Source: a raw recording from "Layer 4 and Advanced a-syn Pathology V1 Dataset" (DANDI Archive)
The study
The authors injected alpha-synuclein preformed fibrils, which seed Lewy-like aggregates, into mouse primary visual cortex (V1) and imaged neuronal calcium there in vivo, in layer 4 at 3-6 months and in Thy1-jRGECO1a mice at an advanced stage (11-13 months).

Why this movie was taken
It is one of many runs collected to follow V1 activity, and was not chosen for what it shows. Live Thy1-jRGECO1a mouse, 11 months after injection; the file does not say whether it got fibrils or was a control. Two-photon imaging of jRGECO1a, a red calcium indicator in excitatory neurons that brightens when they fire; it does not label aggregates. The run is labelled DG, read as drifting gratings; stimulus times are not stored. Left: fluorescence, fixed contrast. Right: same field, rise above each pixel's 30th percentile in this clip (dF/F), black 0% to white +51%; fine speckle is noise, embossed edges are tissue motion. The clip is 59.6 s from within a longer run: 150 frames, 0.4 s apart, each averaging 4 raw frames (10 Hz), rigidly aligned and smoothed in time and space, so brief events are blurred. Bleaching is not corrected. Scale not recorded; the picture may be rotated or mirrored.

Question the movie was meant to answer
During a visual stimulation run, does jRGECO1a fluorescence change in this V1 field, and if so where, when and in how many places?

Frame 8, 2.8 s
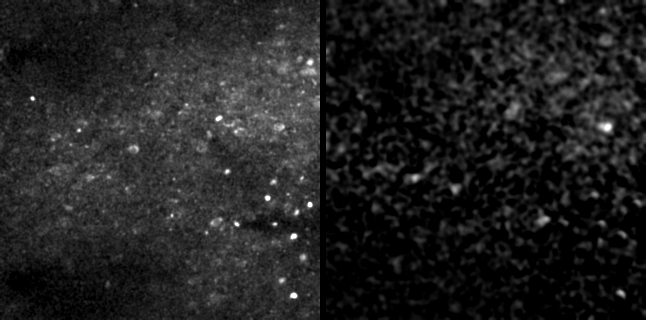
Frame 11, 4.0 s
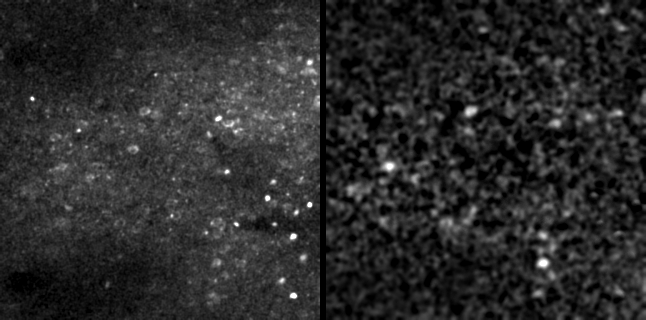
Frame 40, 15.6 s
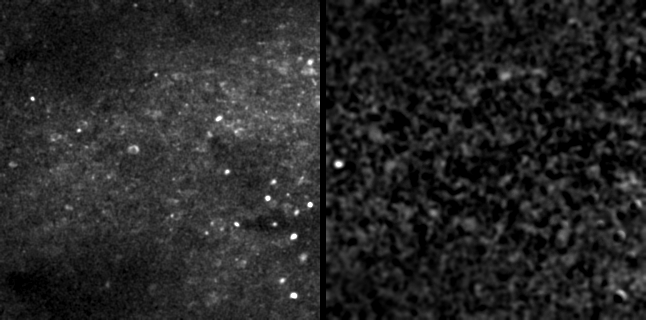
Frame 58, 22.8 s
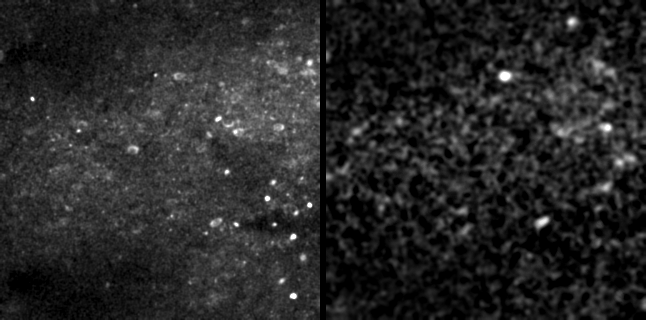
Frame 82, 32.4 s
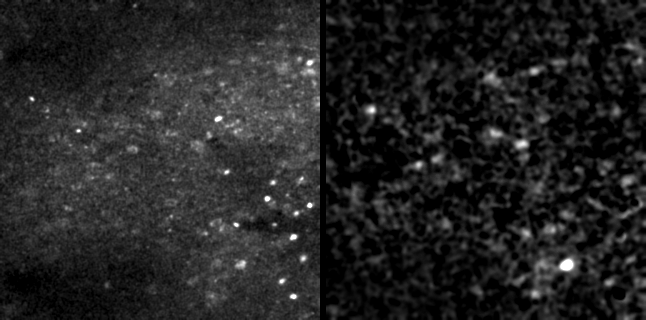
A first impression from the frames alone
Several distinct firing patterns come back 32 s later, including single-cell timings the notes did not pair. The notes pair 24.4 with 56.4 s and 12.4 with 44.4 s. The frames add a third, different pattern: the upper-right soma and the ring-shaped soma beside the dark gap are bright together at 22.0 s and again at 54.4 s. In the kymograph the far-right soma's three events before 28 s, at about 3, 7.5 and 22.4 s, each have a partner about 32 s later, near 35.5, 39 and 54.4 s, though amplitudes differ greatly. Different cells sharing one lag is what a fixed sequence of eight 4 s epochs would give (inference). Against it, some later far-right events (about 37.6, 42 and 51 s) and the upper-right event at 18.4 s lack partners, so any repeat is partial. Fewer than two cycles fit in the clip.

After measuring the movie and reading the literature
Visual neurons probably replay a 32-second stimulus order
In one of three recordings of mouse visual cortex during visual stimulation, 18 of the 40 most active spots matched their own activity best at a delay of 32 seconds, as expected if eight four-second pictures were shown in the same order again.

V1 neurons prefer particular grating directions, so a stimulus list shown in fixed order should make the same cells fire each time it restarts. The deciding tests, the stimulus log and the rest of the run, cannot be done here, and the 32-s repeat appears in only 1 of 3 grating runs.

The clock is solid. Field fluorescence follows a 4-s rhythm in 3 of 3 grating runs, at nearly the same phase from run start, and in 0 of 3 spontaneous runs. Visual drive is the natural reading, although stimulus times are not stored.

In this run the population also resembles itself 32 s later. Of the 40 most active ROIs, 18 have their best lag at 31.6-32.4 s, against at most 7 in shuffles and 2 of 40 in each other grating run. That shuffle treats cells as independent; the stricter population permutation gives p=0.012 after searching ten lags. Three of six epochs have their best match exactly eight epochs later. The effect survives removal of the named cells, motion epochs or strongest pair.

Several measurements go against it. Removing two pairs leaves p=0.056. ROIs chosen by brightness alone show nothing, nor did a first ROI set of dim-edge noise. Three of fifteen activity-based ROI sets miss corrected significance. No shared sequence appears across mice.

The examples offered as new are weak. The far-right soma has 3 of 4 early peaks paired, but lags near 28 and 35 s do as well or better. The upper-right and ring-shaped somata brighten together at 22 and 54 s, yet also at 17.6 s with no joint event at 49.6 s. The 22/54 s event shares a stimulus epoch with the known 24/56 s event. The better support is near 14/46 and 18/50 s.

Smoothing and four-frame averaging act over about a second and cannot create a 32-s lag. The short excerpt can mislead, because it holds fewer than two cycles.

I put a repeating order of eight at about 60% for this run, and randomised order at 30%. A simple ascending order is disfavoured, as similarity at 16 s is below chance. Randomised gratings are standard, and fixed-order gratings with reliable repeats are published (PMC8397766, opened). The record gives no order and no source paper was found. What remains is an inference about an unlogged protocol; it says nothing about alpha-synuclein.

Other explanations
1. Randomised or block-randomised order with coincidental matches. For: 0 of 2 other grating runs repeat at 32 s; other3 instead favours 12 s (p about 0.004 uncorrected; top lag in most ROI sets); randomising is standard. Against: under simulated block-randomised eights, at least 3 of 6 lag-8 pairs share direction in 3% and orientation in 18% of draws. About 30%.
2. Intrinsic ensembles or arousal. For: unpaired firing, such as the far-right burst at 35-42 s and upper-right at 18 s. Against: common 4-s clock in 3 of 3 grating and 0 of 3 spontaneous runs. About 7%.
3. Processing, motion, focus, bleaching. Averaging of 4 frames and 1-2-1 smoothing act over about 1 s and cannot make a 32-s lag; rigid alignment and fixed contrast have no such period. Clipping of the right panel was avoided by using the left. Removing motion epochs leaves p=0.0002; no duplicated consecutive frames. The excerpt could have mattered: 59.6 s allows only six or seven pairs and any one chance pair weighs heavily. About 3%.
4. Chance pairing in busy cells: adequate for the far-right soma, not for the population result.

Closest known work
Nearest: PMC8397766 (opened, passages read): mouse V1 two-photon, 8 repeats of 12 directions 'presented in order', 2 s on and 4 s grey; reliable cell responses across repeats. Same: a fixed cycle makes population responses recur at the cycle length. Different: 12 directions, 72-s cycle, GCaMP6s, known protocol. What is left as new: only the inferred timing (4 s, perhaps 32 s) of an unlogged run; no new biology.
PMC6181368 (opened, passages read): Thy1-jRGECO1a V1 cells, 8 drifting directions, anesthetized, 5-trial averages; the passages read do not state the order; no fibrils.
PMC6448874 (opened, passages read): 8 directions, 3 s plus 5 s grey, pseudo-random order unique to each experiment; the rival design.
PMC8643497 (opened, passages read): fibril-seeded mice, S1, whisking; no gratings in the passages read.
PMC9981605 (not opened, abstract): random versus predictably rotating gratings in V1.

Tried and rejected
ROIs by relative variance were dim-edge noise and gave no 32-s effect (p 0.19-0.62). ROIs by static brightness also gave none; many bright spots here are probably not active somata (inference), but this is a real negative. Activity-based selection uses size of fluctuation, not timing. The peak-brightness ('max') choice in other2 gave p=0.043 at 32 s for one list size, but corrected p=0.42 and top lag 4 s. Cross-mouse alignment of epoch amplitudes modulo 12-60 s found no shared sequence (32 s: r=-0.04, -0.01, 0.29). Planted repeats in 30% of ROIs were detected in 3 of 3 grating runs (median p printed as 0.0 with 500 permutations), but were high-fidelity copies, so weaker repeats could be missed; mean cell 4-s locking is 0.154 here and 0.057 and 0.028 in the other two.

